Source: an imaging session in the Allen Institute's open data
# Inhibition between the pictures: interneurons of upper visual cortex on a blank screen

In this mouse, the inhibitory neurons of primary visual cortex were at their most interesting when there was nothing to see. The most superficial cells, in layer 1 just under the brain surface, sustained more activity on a plain grey screen than during flashed photographs or a film. They began to climb a quarter of a second after each picture disappeared, and if the next picture failed to come they kept climbing. Yet the blank did not erase the picture. Each photograph set nearly every inhibitory cell to its own level, and that pattern stood through the gaps between flashes and lingered for seconds after the photograph was replaced, probably helped by the slowness of the calcium signal.

All of this continued after the animal stopped doing its job. The mouse worked for 13 minutes, gave up, and spent the rest of the hour running, with the wheel often spinning extraordinarily fast. All measurements below come from this one session in one animal.

## The circuit and the experiment

Cortical inhibition is divided among several families. Parvalbumin cells inhibit the cell bodies of the excitatory pyramidal neurons. Somatostatin cells are driven by local pyramidal activity and send axons up to layer 1, where they inhibit dendrites. VIP cells and somatostatin cells inhibit each other, and prefer weak and strong visual contrast respectively (Millman et al., 2020, eLife). Layer 1 has its own interneurons, most of them marked by the gene Ndnf. In auditory cortex these give prolonged inhibition to pyramidal dendrites and are themselves held in check by somatostatin cells (Abs et al., 2018, Neuron).

Here the calcium indicator jGCaMP8s was targeted to all inhibitory families at once, in a five-month-old male. The recording therefore shows how they share the work, but cannot name any cell's family. Eight planes from 30 to 286 µm deep were imaged about 11 times a second, yielding 482 distinct cells. I call the 137 cells at 30 and 72 µm "upper" cells; they lie in layer 1 or near its lower border. The 240 cells at 172 to 286 µm, mostly in layer 2/3, are "deep" cells. The other 105 lie between. Response sizes are percentages of a cell's average fluorescence during the task; this includes some background, so sizes compare only roughly across depths.

One of eight photographs flashed for 250 ms every 750 ms, with grey in between, and the mouse earned water by licking when the photograph changed. There were 321 changes, and 174 flashes were left out without warning. By protocol these were the second set of images, introduced after training and already seen in an earlier session. Five minutes of grey came before and after the hour of flashes, followed by ten passes of a 30-second film.

The standard results held. Population activity rose within 100 ms of a flash. A changed image evoked more than twice the response of a repeated one (4.2% against 1.8%), and 308 cells showed this preference. The extra response lasted for one flash only, and from the third flash to the tenth there was no further decline.

## Upper cells climb whenever the screen stays empty

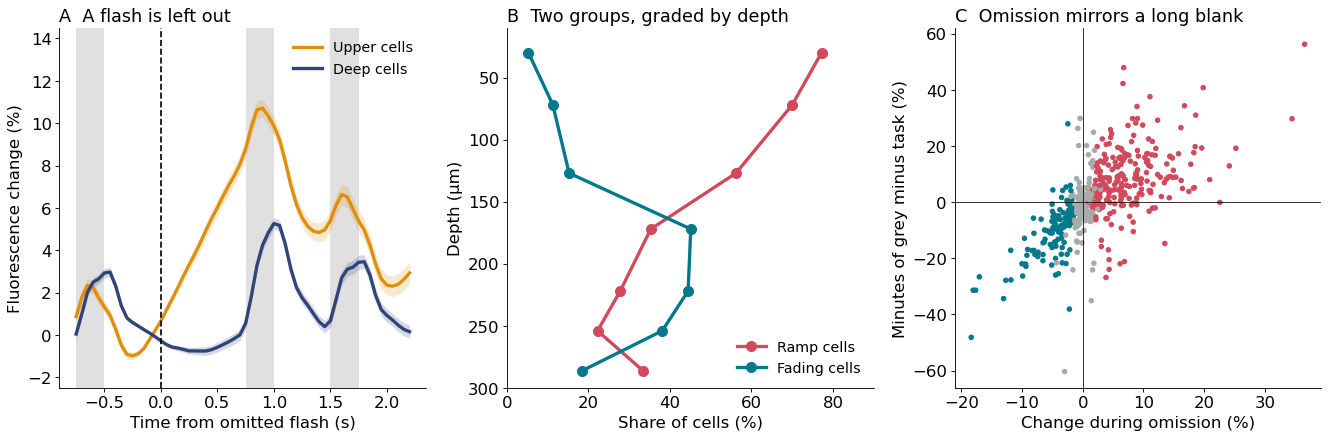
An omitted flash split the population. Activity rose reliably in 229 cells, which I call ramp cells, by a median of 6.4%. It fell in 117 others, the fading cells, by a median of 4.0%. Ramp cells made up 73% of the upper population and 29% of the deep one. Fading cells were rare at the surface (5% at 30 µm) and commonest at 172 and 222 µm (about 45%). In the figure, shaded bars mark the flashes.

The rise looks like a signal of surprise, but its timing says otherwise. Upper cells turned upward about 250 ms before the missing flash was due, when the gap was still an ordinary gap. They climbed at 8.6% per second just before that moment and 10.6% per second just after, with no reliable kink. The ramp was as large when the wheel sped up as it was overall, so braking did not cause it.

A cell's average behaviour in omissions also predicted how it would behave through minutes of grey screen (rank correlation across cells 0.72). Of the ramp cells, 79% were more active in long grey periods than during the task, and 91% of fading cells were less active. The agreement was weakest at 30 µm (0.36), so the two measures are not interchangeable there.

VIP cells are known to ramp between familiar images and through omissions (Garrett et al., 2020, eLife), and electrical recordings show firing that ramps through the omitted flash without interruption (Nitzan and Buzsáki, 2025, Science Advances). Here the behaviour extends to 44 of the 57 cells at 30 µm, a depth at which VIP cells should be a minority. My guess at the mechanism is release from inhibition, although a learned anticipation of the next flash is not excluded. Each picture would recruit cells that suppress the upper population, and the ramp would be its recovery. An omission would then show the first second of the circuit's return to its blank-screen state.

## Layer 1 prefers grey to a film, except for the first 15 seconds

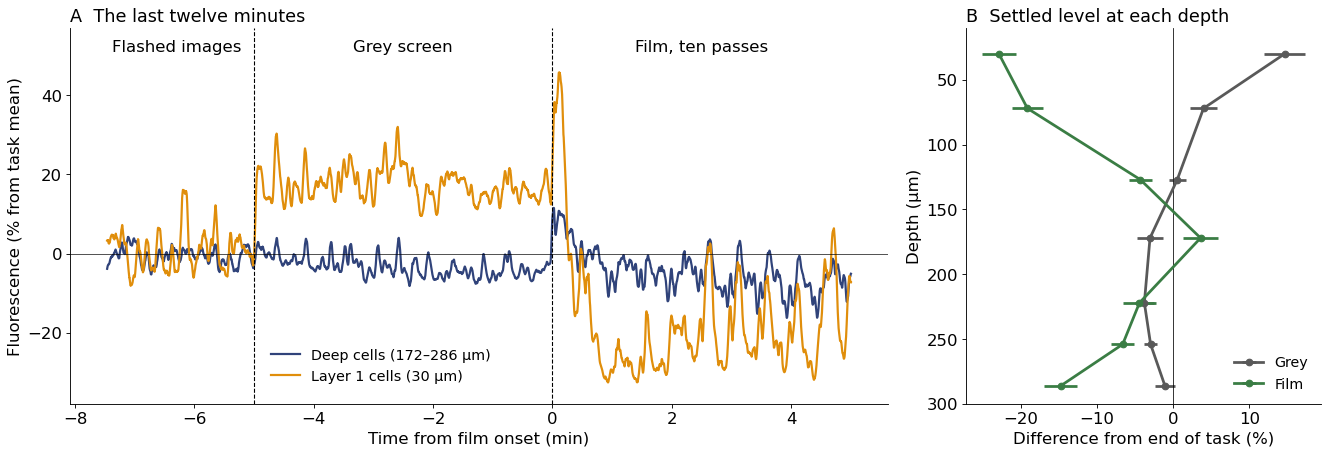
When the flashes ended, cells at 30 µm rose to 15% above their level at the end of the task and stayed high for the full five minutes. They had shown a similar excess, 13%, in the grey period before the task. Cells at 72 µm, which ramped just as strongly in omissions, settled only 4% up after the task. Deep cells sat 1 to 4% lower on grey than at the end of the task.

The film, which came last in the session, pushed layer 1 the other way. From the third pass onward, cells at 30 µm were 23% below their late-task level, and 51 of the 57 were less active than on grey. The ordering survived at matched wheel speeds (20% up on grey, 17% down in the film). Most other depths also fell during the film, including the deepest. Against this trend, 53 cells rose by more than 10%, and they were most concentrated at 172 µm, where they made up 31% of the cells.

The opening of the film was a striking exception. For its first 15 seconds, layer 1 ran 31% above the late-task level. Half a minute later the same frames, at a similar wheel speed, left it 16% below. The surge was not peculiar to layer 1, for it reached 29% at 172 µm. Across all depths, 382 of the 482 cells were more active in that first showing of the opening than in any of the nine later ones. This was a single event, and some planes began rising just before the film as the mouse accelerated.

Two opposed inputs would explain the reversal. Continuous visual drive could recruit somatostatin cells, whose axons then suppress layer 1, and the film-driven cells near 172 µm are candidates for that role. An abrupt change of scene could briefly excite both groups and override the suppression, through arousal-related or top-down input, which layer 1 is known to receive. Both assignments are guesses. If they are right, control of the pyramidal dendrites passes from layer 1 cells to somatostatin cells as the visual scene fills up.

## Each photograph sets a standing pattern across the population

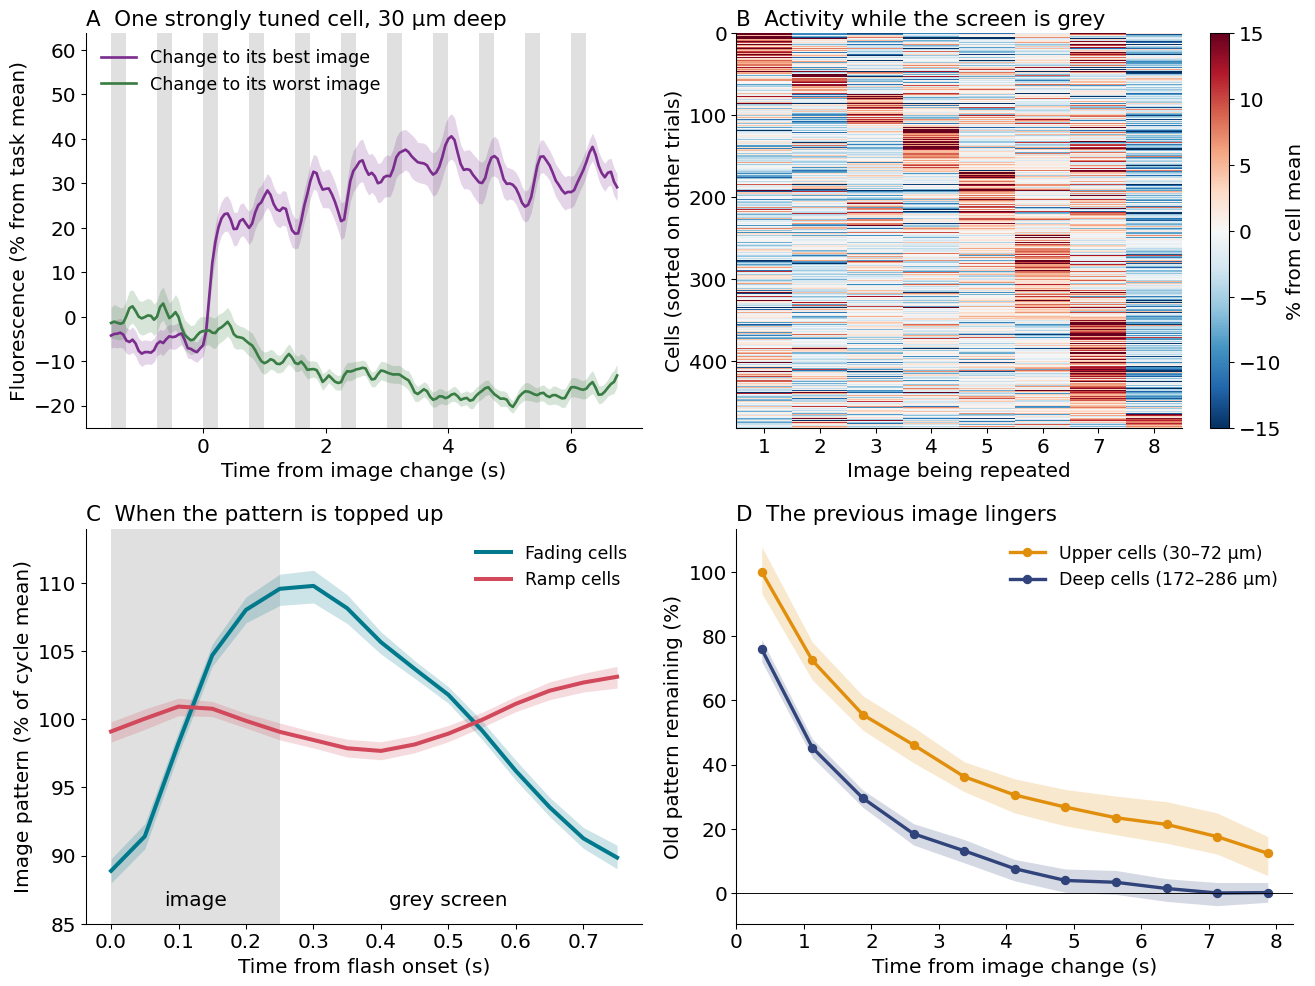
Interneurons are often described as broadly tuned, but these cells told the photographs apart. In the median cell, the jump at a repeated flash differed by 2% between its best and worst image. That is as large as the average jump itself, and the jump depended on the image in about 70% of cells. The level from which the median cell jumped differed by far more, 13%, measured on separate trials from those that defined best and worst. Because calcium accumulates over flashes, the gap between these two numbers probably overstates any gap in firing. In 469 of the 482 cells, activity during the grey gap depended on which photograph was being repeated. Panel A shows one of the strongest examples.

Different cells favoured different photographs, and every photograph was the favourite of some (panel B). From an image's fifth flash onward, the population's activity at the end of a gap identified it on 99% of held-out flashes, where chance is 12.5%. It still did so on 94% of omissions in those stretches, about a second after the picture had last been visible. By then the pattern retained three quarters of its strength.

The pattern belongs to the cells. It survived removal of the glow from surrounding axons and dendrites. Cells that happened to be imaged in two planes gave the same image preferences in both (median correlation 0.99). Wheel speed alone identified the image only 16% of the time. Preferences were also similar in the working period and in the last quarter of the hour (median correlation 0.70).

One photograph, the eighth in the figure, stood out by lowering activity in 80% of cells, although it evoked an ordinary flash response. The total amount of inhibitory activity thus depended on the picture as well. A shared effect of that kind might involve the pupil, for which no record was available. The cell-specific part more probably reflects each interneuron's particular mix of excitation and inhibition, accumulated over repeated flashes.

## Fading cells refresh the pattern during the picture, ramp cells afterwards

The dull explanation for a standing pattern is that calcium clears slowly, so that brief responses pile up. For fading cells this may be the whole story. Their image pattern strengthened by 19% of its average size during and just after each flash, then lost 14% in the following gap (panel C). Across an omission they kept 61% of it, as expected of a passive decay with a time constant of about 1.5 seconds.

Ramp cells did something that passive decay alone cannot do. Their pattern gained nothing overall during the flash, and then grew by 5% (95% interval 4 to 6%) between 150 and 450 ms after the picture had gone. It ended each cycle a little stronger than it began, because it was still building over repeats. Two thirds of ramp cells showed growth in the gap, against a quarter of fading cells. The images that gave a ramp cell its largest jumps also said almost nothing about which images held it highest (median correlation 0.01).

This growth was not special to images, however. Slow differences in a ramp cell's level that had nothing to do with the photograph grew almost as much in the gap, by 4%. The ramp thus enlarges whatever is holding a cell high or low, and no image-specific input need arrive while the screen is blank. My guess is that each photograph leaves a cell more or less excitable, and that a common release from inhibition brings the difference out. An indicator that brightens more steeply at high calcium would look much the same. This is not a lasting memory store: over an omission even ramp cells lost 17% of their pattern.

## The previous photograph lingers longest near the surface

After a change, the old pattern gave way gradually (panel D). It fell to half strength in about 1.0 second in deep cells and 2.3 seconds in upper cells. At the fifth flash of the new image, upper cells still held 36% of the old pattern (95% interval 32 to 41%) and deep cells 13% (9 to 17%).

Each response to a new image thus rode on a background of fluorescence set by its predecessor. The whole population identified the previous photograph on at least 59% of trials at the fifth flash, and on at least 28% at the ninth, six seconds after the change. Chance was 14%.

Most of this reflects a general slowness of the cells. Those whose spontaneous fluctuations on the grey screen faded most slowly also held the old image longest (rank correlation 0.56). With each cell's own slow decay discounted, only 16% of the old pattern remained in upper cells at the second flash, and 3% in deep cells.

Upper cells may clear calcium more slowly, or their firing may really change more slowly, and fluorescence cannot separate the two. If it is firing, layer 1 supplies the dendrites with inhibition shaped by the last few seconds of vision. Other work favours adaptation as the memory that mice use in this task (Hu et al., 2021, PLoS Computational Biology). Nothing here shows that the mouse used the lingering pattern, and most of it was recorded after the animal had stopped responding.

## Over the hour, change responses shrank and ramps grew

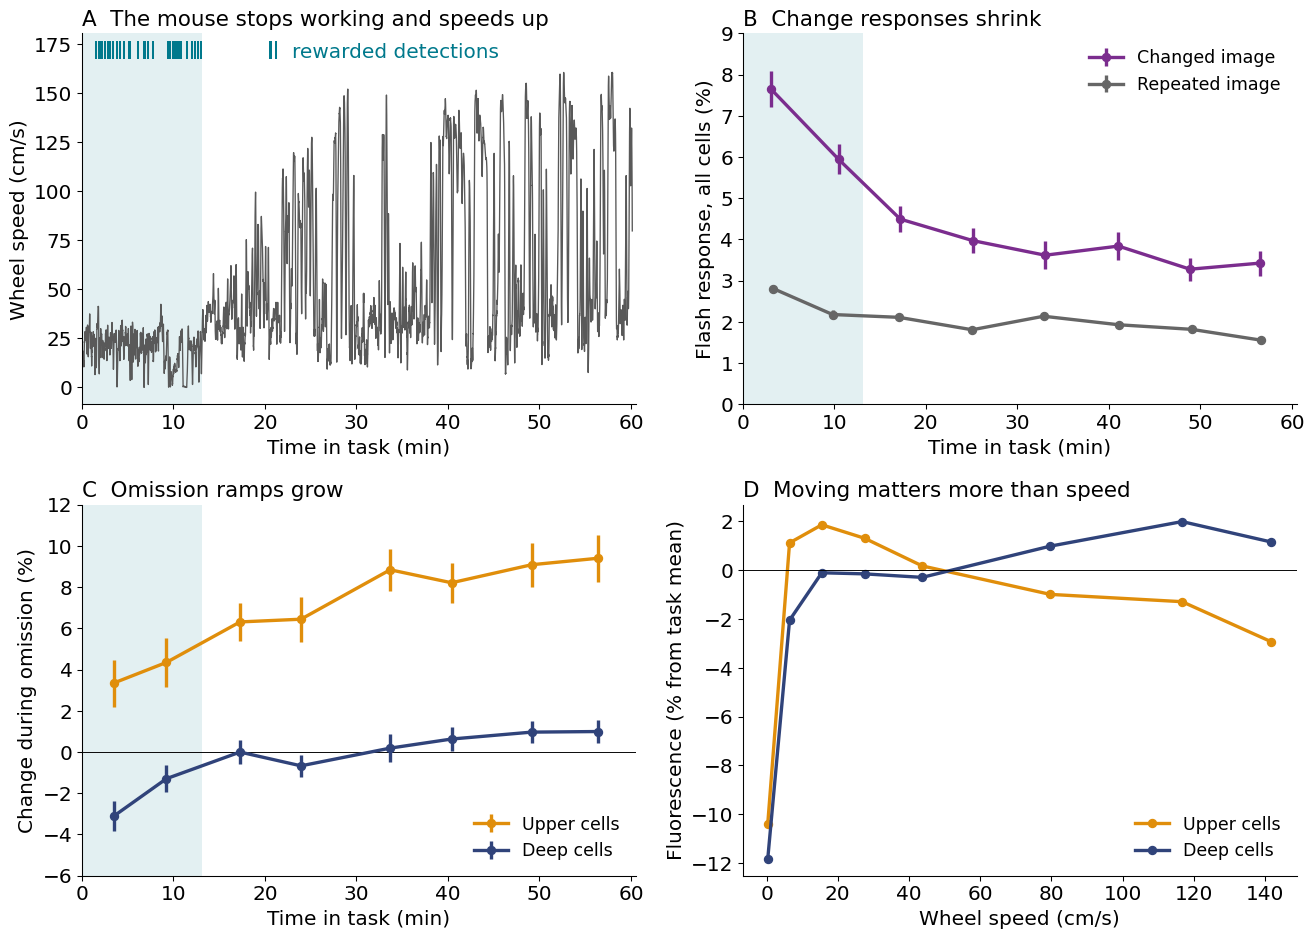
In the first 13 minutes (shaded), the mouse earned rewards on 31 of 42 changes. Afterwards it earned them on 3 of 274. Its drinking had already collapsed at ten minutes, from a median of 14 licks after each reward to 2, so the water may have lost its appeal or stopped arriving. Between the working period and the rest of the hour, the population's response to a change fell from 6.7% to 3.8%, and it fell in 87% of cells. The response to a repeated image dropped less, from 2.5% to 1.9%.

The omission ramp moved in the opposite direction. In upper cells it doubled, from 3.8% to 8.1%, and it grew in 88% of all ramp cells. Deep cells shifted the same way, from a 2.2% fall to roughly no change. Fading of the indicator would not shrink one signal and enlarge the other. Both trends remained at matched wheel speeds, although the ramp then grew less, from about 5% to 8%.

It is tempting to credit the loss of engagement, but neither signal simply switched when the mouse quit. The change response was already falling while the mouse still worked, from 7.6% in the first half of those changes to 6.1% in the second. The ramp went on growing afterwards. A gradual process fits better, such as waning motivation or growing familiarity with the pictures, and one session cannot separate these. Familiarity is known to move VIP cells from image-driven responses toward ramping across days (Garrett et al., 2020), and this may be a smaller version within an hour. The growth also argues against reading the ramp as preparation to lick, since it was largest when the mouse had long since stopped.

## Stopping lowered nearly every cell, while speed shifted the balance

The wheel was still for only 3% of the task. During the one long stop, which lasted 28 seconds, 459 of the 482 cells fell, by about 16% across the population. The population was also below its mean in 13 of 14 shorter stops. Most stops came early and with licking, but licking on the move brought no such fall. Cells imaged in two neighbouring planes dimmed in both, which argues against a shift of focus.

After quitting, the mouse spun the wheel faster than 100 cm/s for a quarter of the time. Such speeds may include some coasting of the disc. Going from about 32 to 129 cm/s raised average activity by only 1%. Beneath that flat mean, about four cells in ten changed by more than 5%, some up and some down. The balance shifted with depth: cells at 222 µm rose by 5.5%, while those at 72 µm fell by 2.3%.

Locomotion is known to activate VIP, somatostatin and parvalbumin cells together during visual stimulation (Pakan et al., 2016, eLife). In this animal that shared drive was close to saturation at walking pace, as might be expected of an arousal signal. Higher speeds redistributed activity among the cells and favoured the deep ones. Because stops were so rare, nearly everything described above is the circuit of a moving mouse.

## Almost no cell was indifferent

Fifty cells showed no reliable difference between the moments before and after a flash, and a conventional survey might call them unresponsive. Yet 48 of them had an image-dependent standing level, and 38 were ramp cells. Nearly all did follow the flashes, dipping after each picture and climbing before the next, in a rhythm that the simple comparison misses. Only two cells in the whole population lacked a flash response, an image-dependent level and an omission response. Cells too dim or silent to be detected are missing from this count.

The small flash responses are in fact the least secure measurement here. With standard correction for surrounding glow, 407 cells rose at a flash; with harsher corrections only 199 to 269 did, and the number preferring a changed image roughly halved. The standing image pattern, the depth gradient of the ramps and the preference of layer 1 for grey all survived those corrections. In these interneurons, the most dependable part of the calcium signal lay in slow rises and falls, much of it expressed between the pictures.

